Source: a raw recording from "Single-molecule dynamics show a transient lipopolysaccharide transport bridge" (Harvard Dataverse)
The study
The authors film single dye-labelled subunits (LptA, B, C, D or E) of the machine that carries LPS from the inner to the outer membrane of bacteria (inferred to be live Escherichia coli), using fast movies for tracking and slower ones for spot lifetimes.

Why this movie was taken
It is one of many recordings, collected to measure how long spots last in untreated and treated cells. This one is untreated, with no stimulus. Grey is fluorescently labelled LptC, the inner-membrane-anchored subunit (tag and dye unknown); cell outlines are not shown. TIRF lights only the cell side next to the coverslip. Exposures of 500 ms are separated by dark gaps: 150 frames, unevenly spaced (1.02-3.68 s, mean 1.25 s), 0 to 186.2 s, the start of a 238 s recording. The view is a spot-rich 30.7 µm crop at 0.080 µm per pixel, smoothed, background-subtracted, at fixed contrast; the brightest objects saturate. There is no bleach or drift correction. Spots can also vanish by bleaching, blinking or leaving the lit zone; some may be dye on the glass.

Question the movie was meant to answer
How long do individual LptC spots stay visible in place in untreated cells, and do they move, appear or disappear?

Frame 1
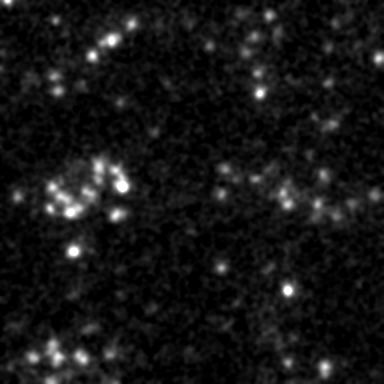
LptC sits in the inner membrane of these bacteria, held by a single transmembrane helix, with its folded domain in the periplasm. From other work, the ATPase LptB powers LptF and LptG to extract LPS from the inner membrane. LptC receives it and passes it to LptA, which spans the periplasm to LptD and LptE in the outer membrane. A free inner-membrane complex should diffuse, whereas one joined through LptA to the far less mobile outer-membrane LptDE should be held nearly still. Spot lifetime can therefore probe how long LptC stays captured in a bridge, although bleaching also shortens it.

At this moment many LptC molecules are confined enough to form compact spots during a 500 ms exposure; fast-diffusing ones would smear out, perhaps adding to the faint haze around some groups. LptC is grouped in patches and short rows a few micrometres long, consistent with discrete sites along rod-shaped cells, and the densest patch probably covers more than one cell. Brightness varies widely, so the brightest spots may hold several labelled molecules or unresolved neighbours. Isolated bright spots could be LptC in sparsely labelled cells or dye on glass. One frame cannot yet distinguish bridged, slowly moving and nonspecifically stuck molecules.

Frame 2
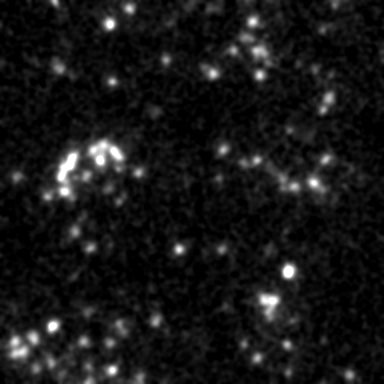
LptC is split between molecules that hold their place for a second and others that are redistributed or change state within it. Nearly all matching spots shift together by about 1.5 µm, so that displacement is the stage or sample, not protein motion. With it removed, many spots keep their relative positions, including several in the rows of probable cells and the brightest isolated one. These LptC molecules are confined on this timescale, as expected for bridged complexes, though dye stuck to glass would look the same.

Other spots turn over. In the dense patch, the brightest one nearly disappears while an elongated group brightens on the opposite flank, and a compact cluster and several single spots appear where there was little signal. Bleaching can explain losses but not gains, so unbridged LptC is probably diffusing along the membrane and pausing or being captured; blinking or entry into the lit zone could also contribute. Two frames about a second apart cannot link a particular loss to a particular gain.

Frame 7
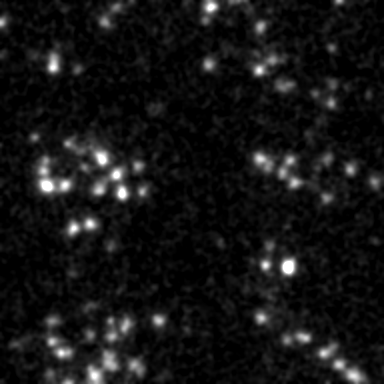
LptC behaves as two populations: a few molecules hold one site for the whole six seconds while most redistribute between exposures. The brightest isolated spot and one at the edge of the upper probable cells stay fixed relative to each other throughout, sharing only a drift of about 0.3 µm. Both fit capture in a bridge, but also dye on glass. The brightest spot dims and then recovers in place, which irreversible bleaching of one dye cannot explain; blinking or label exchange could.

In the dense patch, LptC keeps rearranging within roughly the same area, the left flank fading, brightening and dispersing. The three-lobed group below the brightest spot breaks up and reforms along a curved, cell-length band. LptC at the lower left briefly smears into a streak about 4 µm long, probably mobile molecules sharing one cell's membrane. Meanwhile a single spot near mid-field fades out without moving, which could be either release or bleaching.

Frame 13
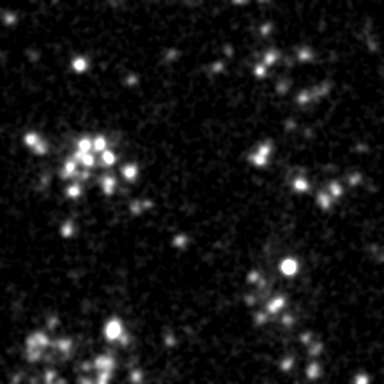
Mobile LptC keeps redistributing within the probable cells, while some molecules dwell at one site for seconds. The dense patch changes arrangement with almost every exposure, from a ring-like group to an arc to a compact cluster of bright spots, yet stays in much the same area. It is at least as bright as before, so labelled molecules have not been lost faster than they become visible there. Diffusion punctuated by brief captures would do this; blinking probably adds to it.

Beside the patch, a faint site brightens sharply at 11 s and stays lit for at least 4 s. Near mid-field, a new spot arrives at 10 s and holds within a few tenths of a micrometre until now. Such arrivals could be LptC being captured into bridges, or dye switching back on.

The two long-lived spots keep their positions without noticeable drift. The brightest falls to less than half its signal at 12 s and recovers in place by 14 s, so a brief drop in brightness is not necessarily release.

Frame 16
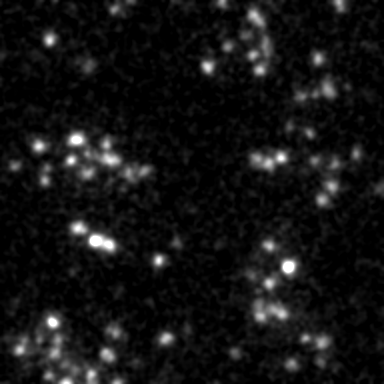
LptC keeps exchanging between brief dwells and motion. Just below the dense patch, one spot fades to a trace by 16 s; by 17 s four spots lie in a row about 3 µm long, and three bright ones are there now. Several gains together in one cell-length area could mean mobile LptC pausing on a single cell, or that cell tipping into the lit zone; bleaching cannot explain them.

In the patch, LptC blurs together at 16 s, sharpens into spots at 17 s, then ends dimmer and more spread out. One spot on its lower flank holds from 15 to 17 s and is gone at 19 s, a dwell ended by release, bleaching or blinking.

The mid-field spot that arrived at 10 s fades almost in place, while another appears over 2 µm away by 17 s and stays put; that need not be the same molecule. The two long-lived spots remain fixed, the brightest dimming at 17 s and recovering.

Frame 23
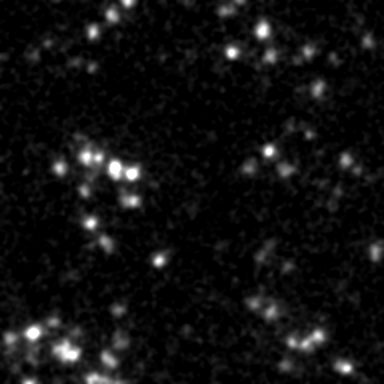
LptC held at long-lived sites begins to lose its signal, while mobile LptC keeps regrouping. The brightest isolated spot stays bright to 22 s, is clearly weaker by 25 s and is only a trace now. The other long-lived spot, at the lower end of the upper cells, holds its place to 25 s and has gone by 27 s. Release or bleaching could end either dwell, and the brightest has recovered before. The mid-field spot present since 17 s remains fixed, making drift or focus loss unlikely.

Below the dense patch, all three bright LptC spots fade by 20 s, almost nothing remains at 21 s, and three spots line the same axis at 22 s. Blinking, cell tilt or LptC diffusing and pausing again could do this; permanent bleaching alone could not. The patch itself dims, gathers into a bright band at 21-22 s, then separates into spots. On the opposite side, a group becomes compact by 21 s, spreads into haze at 26 s and resolves into three spots, probably mobile LptC pausing again.

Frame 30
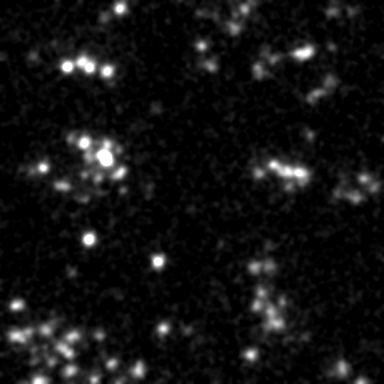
LptC continues to move within separate membranes, with only rare sites held for long. In the upper-left cell, LptC goes from faint at 27 s to two bright spots at 29 s, one at 30 s, several again by 32 s, one at 35 s and a row of four spanning about 3 µm now. These gains and losses along one axis fit mobile LptC pausing within a single cell, helped by blinking or tilt. To the right, LptC blurs along the central band at 30 s, regathers, blurs again at 35 s and sharpens into bright spots a second later. Below it, LptC repeatedly traces a curved line several micrometres long, probably along one cell or two end to end.

In contrast, the mid-field spot present since 17 s has kept its place for about 19 s at much the same brightness. It could be bridged LptC or dye on glass. The formerly brightest site has no signal above background from 30 s to now, already far longer than its earlier dips; release, bleaching or a long dark state would each look like this.

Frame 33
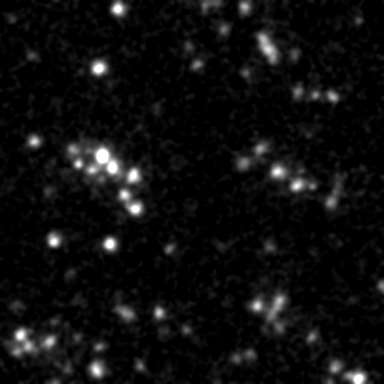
LptC gives up one of its longest dwells here while mobile molecules keep switching sites. The mid-field spot fixed since 17 s is at its usual brightness at 37 s and is gone by 39 s, lost within a single interval after a dwell of about 20 s. An all-or-none loss at a held position suggests one molecule or one dye; it fits release from a bridge or bleaching equally well. The faint spot at 40 s is over 1 µm away and need not be the same molecule.

Below the dense patch, one bright LptC spot at 36 s becomes part of a row about 5 µm long by 37 s. The middle site then empties, one end site holds until 40 s, and the other goes from blurred to faint to sharp. This fits LptC pausing at different places along one probable cell, with blinking also possible.

In the patch, a bright core stays put throughout, probably several labelled molecules, while neighbours rearrange and spots sharpen along its lower flank. The lower-right group hazes at 39 s and resharpens.

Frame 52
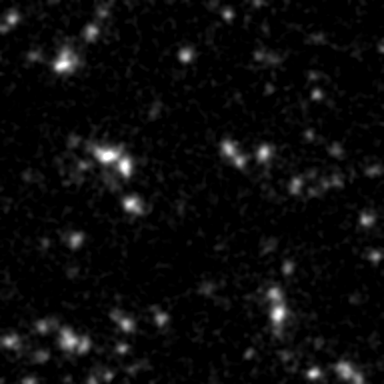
LptC keeps redistributing within the same probable cells, and most sites it occupies are lit for only an exposure or two. The dense patch's bright core, steady in the last interval, is gone by 44 s, when LptC is spread over many dimmer spots. That makes it a temporary overlap or clustering of molecules rather than a lasting assembly. The patch regathers at 47 s, falls to about a third of its 60 s signal at 51-52 s, lights up in a crowded row at 60 s and is sparser again now. Bleaching alone cannot explain that recovery, and the lower-left cells stay spot-rich at 52 s, so a field-wide focus loss is unlikely. Diffusion with brief captures fits, helped by blinking or cell tilt.

The site of the formerly brightest spot lights again. After about 17 s of darkness, LptC signal returns within about 0.1 µm of the old position at 47-50 s, and again at 59-60 s. A long dark state of the same dye would do this, as would new LptC captured at the same site.

Just below the patch, LptC appears at different points along one 5 µm line, probably mobile molecules in one or two cells. At the patch's lower tip, spots recur from 51 s but wander by about half a micrometre.

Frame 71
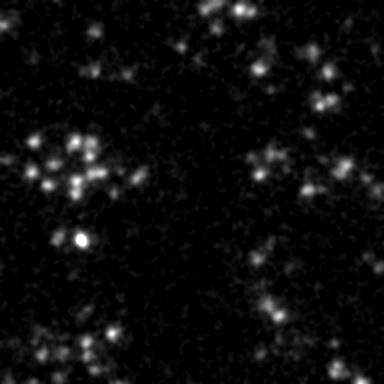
Most LptC still samples its membrane in brief pauses, and the labelled pool is far from exhausted, although about a fifth fewer spots are lit per exposure than at the start. In the dense patch, LptC breaks into separate clusters by 67 s, crowds brightly around the edges at 71 s, is sparse at 75 s, then spreads into about a dozen spots over about 9 µm, so the patch almost certainly covers several cells. Mobile molecules returning from the unlit membrane and pausing would do this; blinking or tilt may help.

Near the upper edge, LptC forms a row at 71 s and a continuous streak at least 4 µm long at 75 s, probably molecules diffusing along one cell during the exposure.

Lasting captures are rare, but two begin here. Among the lower-left cells, a spot appears at 65 s and is lit at one place in every exposure to 87 s. On the patch's lower-left flank, another switches on within one interval at 79 s and holds to 87 s. Both fit LptC caught in a bridge, or dye landing on glass. The lower-tip site, by contrast, is empty at 71 and 80 s but occupied at 75 and 84 s, so repeated visits or blinking fit better than one long capture.

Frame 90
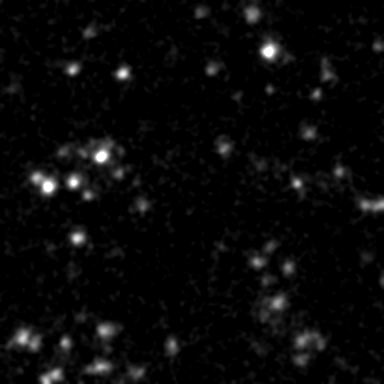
LptC at one lower-left site now ends the longest bright hold so far. Lit in every exposure from 66 s and confined to about 0.1 µm, it keeps much the same brightness to 106 s and is lost by 107 s, a dwell of about 41 s. The all-or-none loss suggests one molecule or one dye, ended by release from a bridge or by bleaching. The spot on the dense patch's lower-left flank, lit since 79 s, is just as fixed to 111 s, with no gap and little change in brightness as far as saturation allows. That fits a stable bridge to the outer membrane, or dye on glass. A dimmer spot beside the patch also stays within about 0.3 µm from 91 s, and in the upper-left cell a spot arrives by 104 s and holds to 111 s.

Around these sites LptC stays mobile. In the patch it smears into a streak at 100 s, crowds into a bright cluster at 107 s, then thins out. The central band's bright row, nearly 5 µm long at 107 s, is almost gone at 111 s, while other spots stay bright, arguing against a field-wide focus loss. Just below the patch, spots recur near one site from 87 to 106 s but shift by up to about 1 µm and drop out between bright exposures, so they are repeated visits rather than one capture.

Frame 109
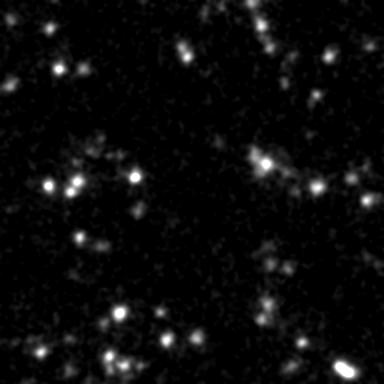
LptC on the dense patch's lower-left flank now has an apparent dwell of about 55 s. The spot there is lit in every exposure from 79 s and stays within about 0.1 µm, with only small dips in brightness. One dye on one held molecule could give this steady signal, so a stable bridge fits; dye on glass remains possible.

Two more lasting spots begin. One, left of the upper-left cell, brightens within one interval at 118 s after a faint trace and is still there now; hardly any LptC was seen around it before, so dye on glass is a serious alternative. The other, near the upper edge, is lit from 116 s along a cell where LptC often moves.

Inside the patch, one LptC site is held from 115 to 129 s within a few tenths of a micrometre and is gone by 131 s, a capture of about 15 s. A brighter neighbour saturates beside it at 122 s, joined by a bright branch, but it wanders by about 0.5 µm and is not always visible, as expected of molecules passing through.

In the upper-left cell, LptC shifts along one 3 µm axis, so the spot noted from 104 s was only a short pause. At lower right, LptC smears into a streak about 4 µm long at 122 s and is compact by 127 s. The central band refills from 115 s, so its earlier loss was not permanent bleaching.

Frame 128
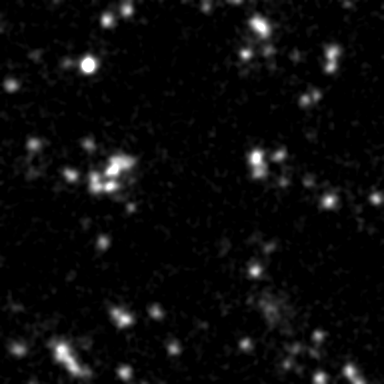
LptC at the flank site finally lets go or goes dark. The spot on the dense patch's lower-left flank is as bright as ever at 144 s, is lost within a single interval by 145 s and has not recovered by 159 s, ending an apparent dwell of about 65 s. Release from a bridge or bleaching would look alike, and the one-step loss suggests one molecule or one dye. The spot beside the upper-left cell, lit since 118 s, dims to about a third at 155 s and returns in place, so stage drift does not explain the flank loss.

Other LptC remains mobile. In the patch it forms a 4 µm diagonal streak at 139 s, separates into spots by 147 s, is nearly dark at 155 s and crowds brightly again now. At the patch's lower tip, a dim spot appears at 154 s and holds. Just below, LptC occupies different points along one line, fitting pauses at different places rather than one fixed bridge; two of them, 2.4 µm apart, are both held from 150 to 154 s. In the upper-left cell, LptC reaches saturation at one site by 159 s, probably several labels overlapping.

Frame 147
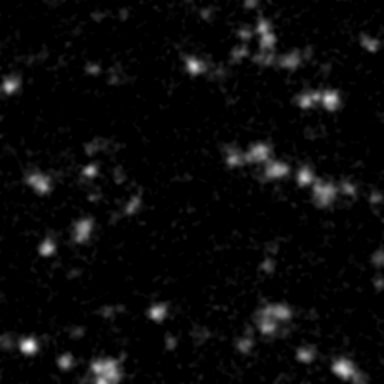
LptC now shows that even its brightest local accumulation can be brief. The saturated site in the upper-left cell is empty by 162 s, and by 170 s LptC appears about 1 µm away as a streak with one bright end. Several labels bleaching together within 3 s is unlikely, so molecules probably dispersed or left the lit zone.

In the dense patch, LptC passes from crowded to sparse, then forms three spots along a 2-2.5 µm line at 175 and 179 s, and has mostly gone now. At its lower tip, a dim spot lit since 154 s stays within about 0.1 µm. Brighter LptC overlaps it at 166-169 s, lies about 0.8 µm away at 170-172 s and leaves, and the dim spot remains as before. That fits a mobile molecule passing a fixed one better than loss of label at one loose site.

New lasting spots also start at 160 s: one at the left end of the central band, formerly almost dark, and one on the curved line below it, both lit from then to now. Bleaching cannot produce such arrivals; capture, unblinking or dye settling on glass could.

LptC also refills the central band, dim at 170 s but now nearly 10 µm long, probably spanning several cells. Slightly broader spots across the field may reflect a small focus change, so part of this rearrangement could be optical.

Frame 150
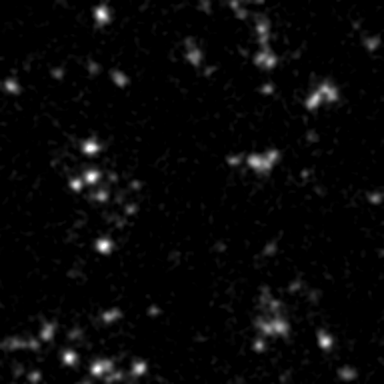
LptC ends this stretch as it began, with molecules held for seconds beside others that move between exposures. Spots are sharper across the field by 184 s, supporting the suspected focus change: part of the central band's breadth at 182 s was optical.

In the central band, LptC at the left end, lit since 160 s, keeps its place within about 0.2 µm in all four views, while a spot farther along holds to 185 s and is only a trace now. Between them, LptC regathers into a saturated cluster at 185 s, then dims and spreads, probably mobile molecules meeting briefly.

In the left-hand cells, LptC forms a row about 3 µm long by 184 s; its upper two sites persist to 186 s, fitting short captures. Farther down, a spot appears over 1 µm from the 185 s site, by movement or replacement. An isolated lower spot fades in place after 184 s, through release, blinking or bleaching. After three minutes about two-thirds as many spots are lit per exposure as at the start, so bleaching or other loss is gradual, but these views alone cannot separate unbinding from dye loss.

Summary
LptC, anchored in the inner membrane by one helix, receives extracted LPS and hands it to LptA. In other work, LptA joins it to the outer-membrane LptDE (PMC9972910), so bridged LptC should stay still while free LptC diffuses. After one shared 1.5 µm sample shift by 1 s, LptC showed both behaviours. Most labelled molecules rearranged between exposures within the same probable cells, smearing into streaks and regathering, as in the dense patch, whose signal fell to about a third of its 60 s level at 51-52 s. A few sites held: the brightest isolated spot to about 25 s; a mid-field spot from 17 to 37 s; a lower-left spot from 65 to 106 s; one on the patch's flank from 79 to 144 s; and several that began late and were still lit at 186 s, two of them from 116-118 s. The mid-field, lower-left and flank spots each vanished within one interval. Lit spots per exposure fell from about 96 to 66, so the visible pool shrank slowly but was not exhausted. Mobile LptC with occasional capture fits, though dye behaviour contributes.

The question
Partly. About two-thirds of the clear spots were lit at one place in a single exposure only, and about nine in ten for no more than four exposures (about 5 s), though crowding makes this approximate. A small minority lasted about 15-40 s, one lasted about 65 s, and at least two had lasted about 70 s when the stretch ended. One dim spot at upper right stayed lit from 4 to 186 s. Spots clearly appear (17, 79, 118 and 160 s), disappear in place (37-39, 106-107 and 144-145 s) and redistribute along cell-length lines (27-36, 100 and 139 s). Individual movement is only inferred, because dense neighbours and dark gaps prevent linking a loss to a gain. Bleaching, blinking and dye on glass mean these are visible lifetimes, not bridge lifetimes. In a companion recording with cell outlines, the two longest-lasting spots lay about 2 µm from any cell, so the longest dwells here need particular caution.

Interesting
First, LptC signal can go dark and return in place: the brightest site lost its signal by 30 s and relit at 47-50 s and 59-60 s within about 0.1 µm. This could be blinking or new LptC entering an existing site. Confidence is high that recovery occurs, low on cause. Two-colour LptC and blinking controls in fixed cells would help.

Second, saturated accumulations form and disperse, as at 122-131 s in the patch and 159-162 s at upper left. They could be transient LptC clustering or chance overlap in crowded membrane. Confidence in clustering is low; compare with simulated random diffusion, and repeat at sparser labelling.

Third, the patch's lower tip is visited repeatedly (51-68 s, wandering by about 0.5 µm), then holds a fixed dim spot from 154 s that brighter LptC joins and leaves at 166-172 s. Clustered LptDE partners might recapture LptC there. Confidence is low. Imaging labelled LptD together with LptC, and repeating after LptA or LptD depletion, would test whether revisits mark bridge sites.

